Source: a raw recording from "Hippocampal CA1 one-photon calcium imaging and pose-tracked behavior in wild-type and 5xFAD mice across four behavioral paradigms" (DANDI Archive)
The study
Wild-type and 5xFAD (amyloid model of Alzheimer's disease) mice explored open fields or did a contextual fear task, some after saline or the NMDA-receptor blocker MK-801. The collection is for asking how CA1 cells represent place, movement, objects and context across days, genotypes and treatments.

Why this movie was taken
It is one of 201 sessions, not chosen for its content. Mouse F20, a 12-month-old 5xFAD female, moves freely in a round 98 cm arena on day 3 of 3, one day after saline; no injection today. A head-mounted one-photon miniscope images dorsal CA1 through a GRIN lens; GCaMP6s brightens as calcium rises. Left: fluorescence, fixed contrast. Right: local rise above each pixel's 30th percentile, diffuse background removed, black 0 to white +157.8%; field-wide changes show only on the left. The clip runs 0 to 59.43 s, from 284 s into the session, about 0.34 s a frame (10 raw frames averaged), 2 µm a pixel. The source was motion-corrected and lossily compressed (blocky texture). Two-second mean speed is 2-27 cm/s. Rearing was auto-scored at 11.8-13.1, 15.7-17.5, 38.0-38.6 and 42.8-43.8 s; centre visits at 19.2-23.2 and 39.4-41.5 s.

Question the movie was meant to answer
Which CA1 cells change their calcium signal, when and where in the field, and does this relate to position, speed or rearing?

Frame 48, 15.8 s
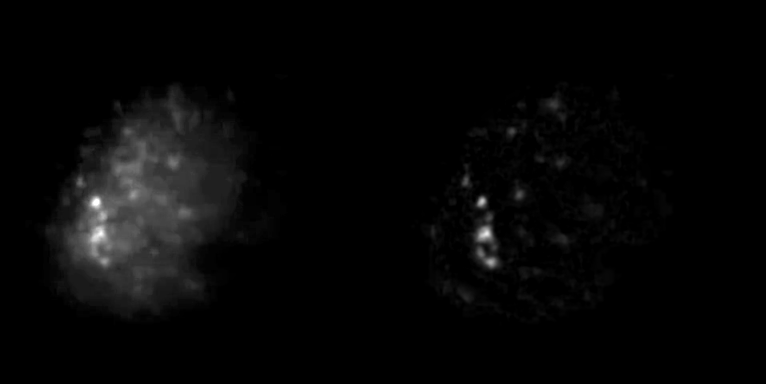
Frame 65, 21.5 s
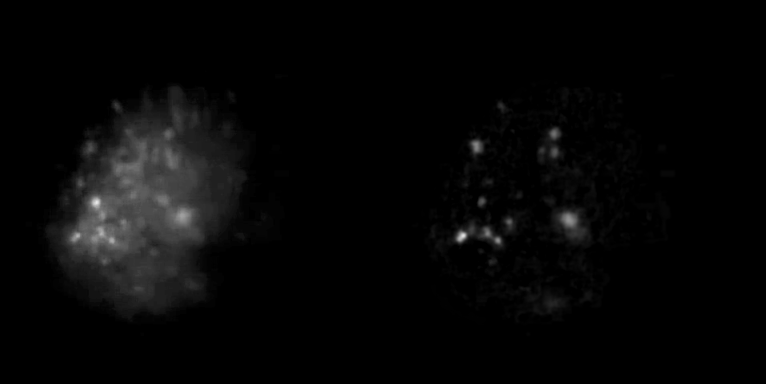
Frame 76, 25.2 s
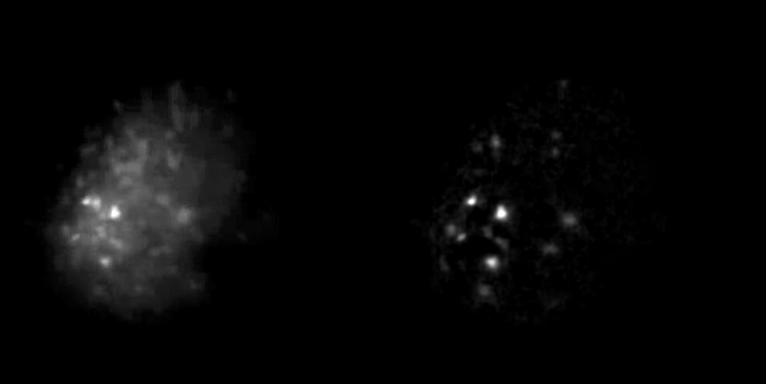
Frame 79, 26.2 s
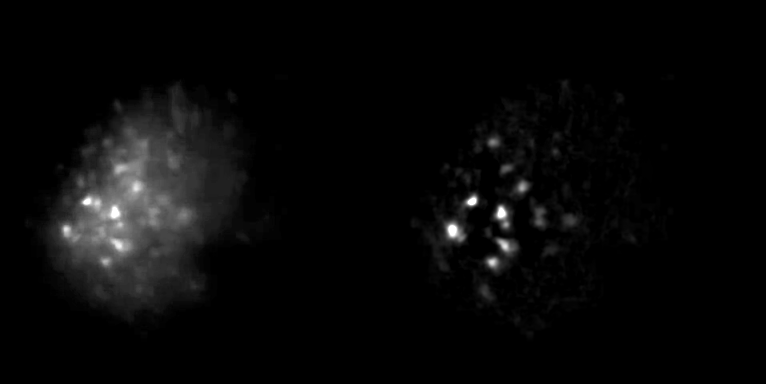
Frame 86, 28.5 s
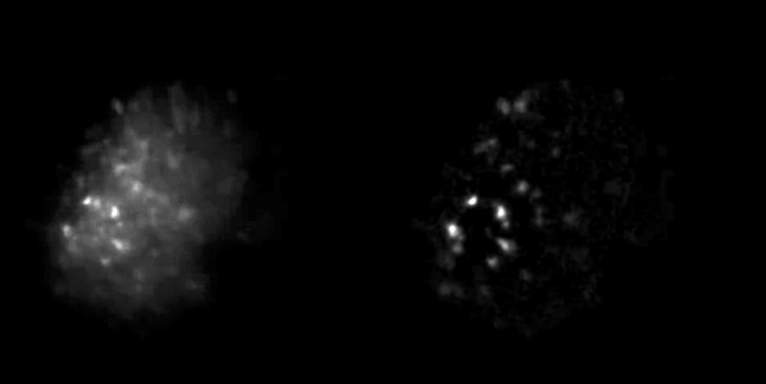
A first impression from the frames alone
The same two CA1 cells appear to be active before each of three flank cluster surges. By eye in the close-ups, the soma that jumps first at about 14.1 s, the flank soma of 33-38 s and the soma that strengthens from about 56-58 s lie at the same site. A small source at the same spot to its right accompanies it at 15.1, 35.6 and 57.4 s. Each time a wider group then fires (15.8, 40.3-40.6 and 59.1-59.4 s), and in the last two surges the right companion stays flat. The surges differ in their other members. The notes treat these as separate cells and do not report the repeated order. A consistently leading cell could be a hub, a cell that receives the shared input at lower threshold, or a hyperexcitable cell near a plaque; all three are inference. Three repeats are few, leads vary from about 2 s to several seconds, and leftover calcium from the 40 s surge may make the cell look early at 56 s.

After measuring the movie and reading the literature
Early cells before bursts: not beyond chance
In one minute from one Alzheimer's-model mouse, a bright spot in the hippocampus and its neighbour light up together before 3 of 3 chosen nearby bursts, but the spot may be two cells, one of the bursts' main cells also fires without them, and three bursts are too few to tell a loose lead from chance.

What could not be tested comes first: the full session with demixed traces, exact position and plaque or cell-type labels. With three surges, a loose lead is nearly untestable: a planted leader with 1-5.4 s leads was detected in only 4-42% of runs. A tight leader, within 1.3 s before every surge, would have been detected and is excluded.

The order described by the first reader is there. Site A rises in three bouts, at 13.8, 33-35 and 56-58 s, and local groups follow 3 of 3, at 15.1, 40.0 and 59.1 s. A small source B, about 28 µm to the right, rises within one frame of A at 5 of B's 5 onsets. This co-activity is unusual: the next best of 105 pairs matches twice, and shuffles reach five in 0.4%. B is flat at the last two surges, as described, and the 56 s rise is not leftover calcium.

Two points change. Site A is probably two sources, because its peak moves about 12 µm between rises while the field and B's local peak hold still; a soma with its dendrite, or contamination at 35 s, could mimic this. And the 40 and 59 s surges share their ensemble: r = 0.88 at the last frame, 0.74 the frame before. That repeat rests on two frames, because the clip ends there.

A leading role is not supported. A precedes all three surges only with a window near five seconds, which shifted copies of A match in 11% of cases; some source does so in 43% of full shuffles. Leader pairs number 6, with 6.4 expected. The main follower fires at 3.0 s without A or B, so they precede 3 of its 4 onsets (P = 0.11-0.26). A day earlier A is silent while followers fire.

Some results lean the other way. A and B are the only sources that lead all three; A bouts are followed 3 of 3 times (P = 0.08); two leads are within 1.3 s (P = 0.07); and another mouse, F14, has more leader pairs than its shuffle (130 vs 102, P = 0.005).

My reading, at about 65%, is a co-active, perhaps place-tuned pair that came early by chance or along a repeated path. Hub and plaque accounts are untested. Frame averaging cannot create leads of a second, but one-photon blur can merge cells, and the short excerpt selects few events.

The record mentions no leaders; the dataset's paper was not found. The nearest opened work, on CA1 synchronous ensembles (PMC12517686), makes such ensembles familiar; this is one more instance.

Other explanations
1. Repeated path through place fields (about 40%; compatible with the best explanation). For: 3 of 6 A onsets fall within 0.7 s of wall-to-middle crossings. Against: P = 0.067, two other sources match as many; 4 of 7 crossings have no A event; exact position not supplied.
2. Hub cell or shared input at lower threshold (about 12%). For: 3 of 3 order, and low power to reject it. Against: base rates at chance; the follower fires without A; B is flat at two surges.
3. Hyperexcitable cell near a plaque (under 5%). For: 12-month 5xFAD. Against: A silent in the S2 clip; six events are not extreme beside sources with 4-5. No plaque label: untested.
4. Leftover calcium makes A look early at 56 s (under 5%). Against: fresh rise of the lower source from baseline, with B.
5. Optical crosstalk makes B (under 10%). Against: B/A rise ratio varies, and B stays flat while brighter sources surge. B as a process of an A cell remains possible.
6. A is two adjacent cells (about 65%). For: 12 µm displacement with B's local peak and the field steady. Against: lossy one-photon data, contamination at 35 s, and soma plus proximal dendrite could mimic it.

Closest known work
Passages, not whole papers, were opened.
Nearest: PMC12517686, CA1 synchronous ensembles during novel exploration, with background that place cells co-activate in an order matching the trajectory. Same: ensembles and order in exploring mice. Differs: voltage imaging, about 25 ms windows, no AD model.
PMC7486410: early-born GABA hub cells; stimulation affects synchrony in neonates, and they correlate with assemblies in adults in vivo. Same: hub idea. Differs: identified interneurons and causal tests.
PMC12933062: two-photon CA1 in foraging mice finds no local clustering of place fields and warns of bleed-through. Same: neighbour relations in open arenas. Differs: tuning, not order.
PMC9723144: miniscope CA1 in aged APP/PS1 mice, more hyperactive cells in running; its references list near-plaque hyperactive clusters. Differs: rates and LFP coupling.
PMC12405281: 5xFAD CA1 miniscope with network-spike measures in fear conditioning. Differs: no leading cells in the passages read.
PMC13364672: CA1 hub dominance under anti-NMDAR antibodies, light anaesthesia.
Left as new: only this instance, one tightly co-active pair and one local ensemble seen twice in one clip.

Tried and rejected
- B's first hand-placed seed (114,247) missed its peak at (108,246) and was re-measured.
- Local NMF leaked between neighbours (B showed a small 40 s rise, against the flat reading); replaced by fixed-source fits.
- Single-Gaussian fits at A failed at 14 and 58 s; at B they scattered widely at 14-35 s (SD 2-4 px in y) and gave y = 249.8 at 56 s.
- Wall-to-middle crossings: suggestive only.
- In S2 the 58 s rise at B's site is contaminated by (103,242).
- F14's leader-pair excess: could come from clustered events that independent shifts destroy (inference), not tested.
- Leader windows of 1.3-7.1 s gave P from 0.07 to 0.29; none below 0.05.
Data limits: 10 raw frames are averaged, so order within 0.34 s is invisible, but this and the resizing cannot create leads of 1 s or more. Slow GCaMP6s, one-photon blur and compression can merge cells and invent identity. The 59-s clip selects few surges, and its end leaves only frames 177-178 of the third.

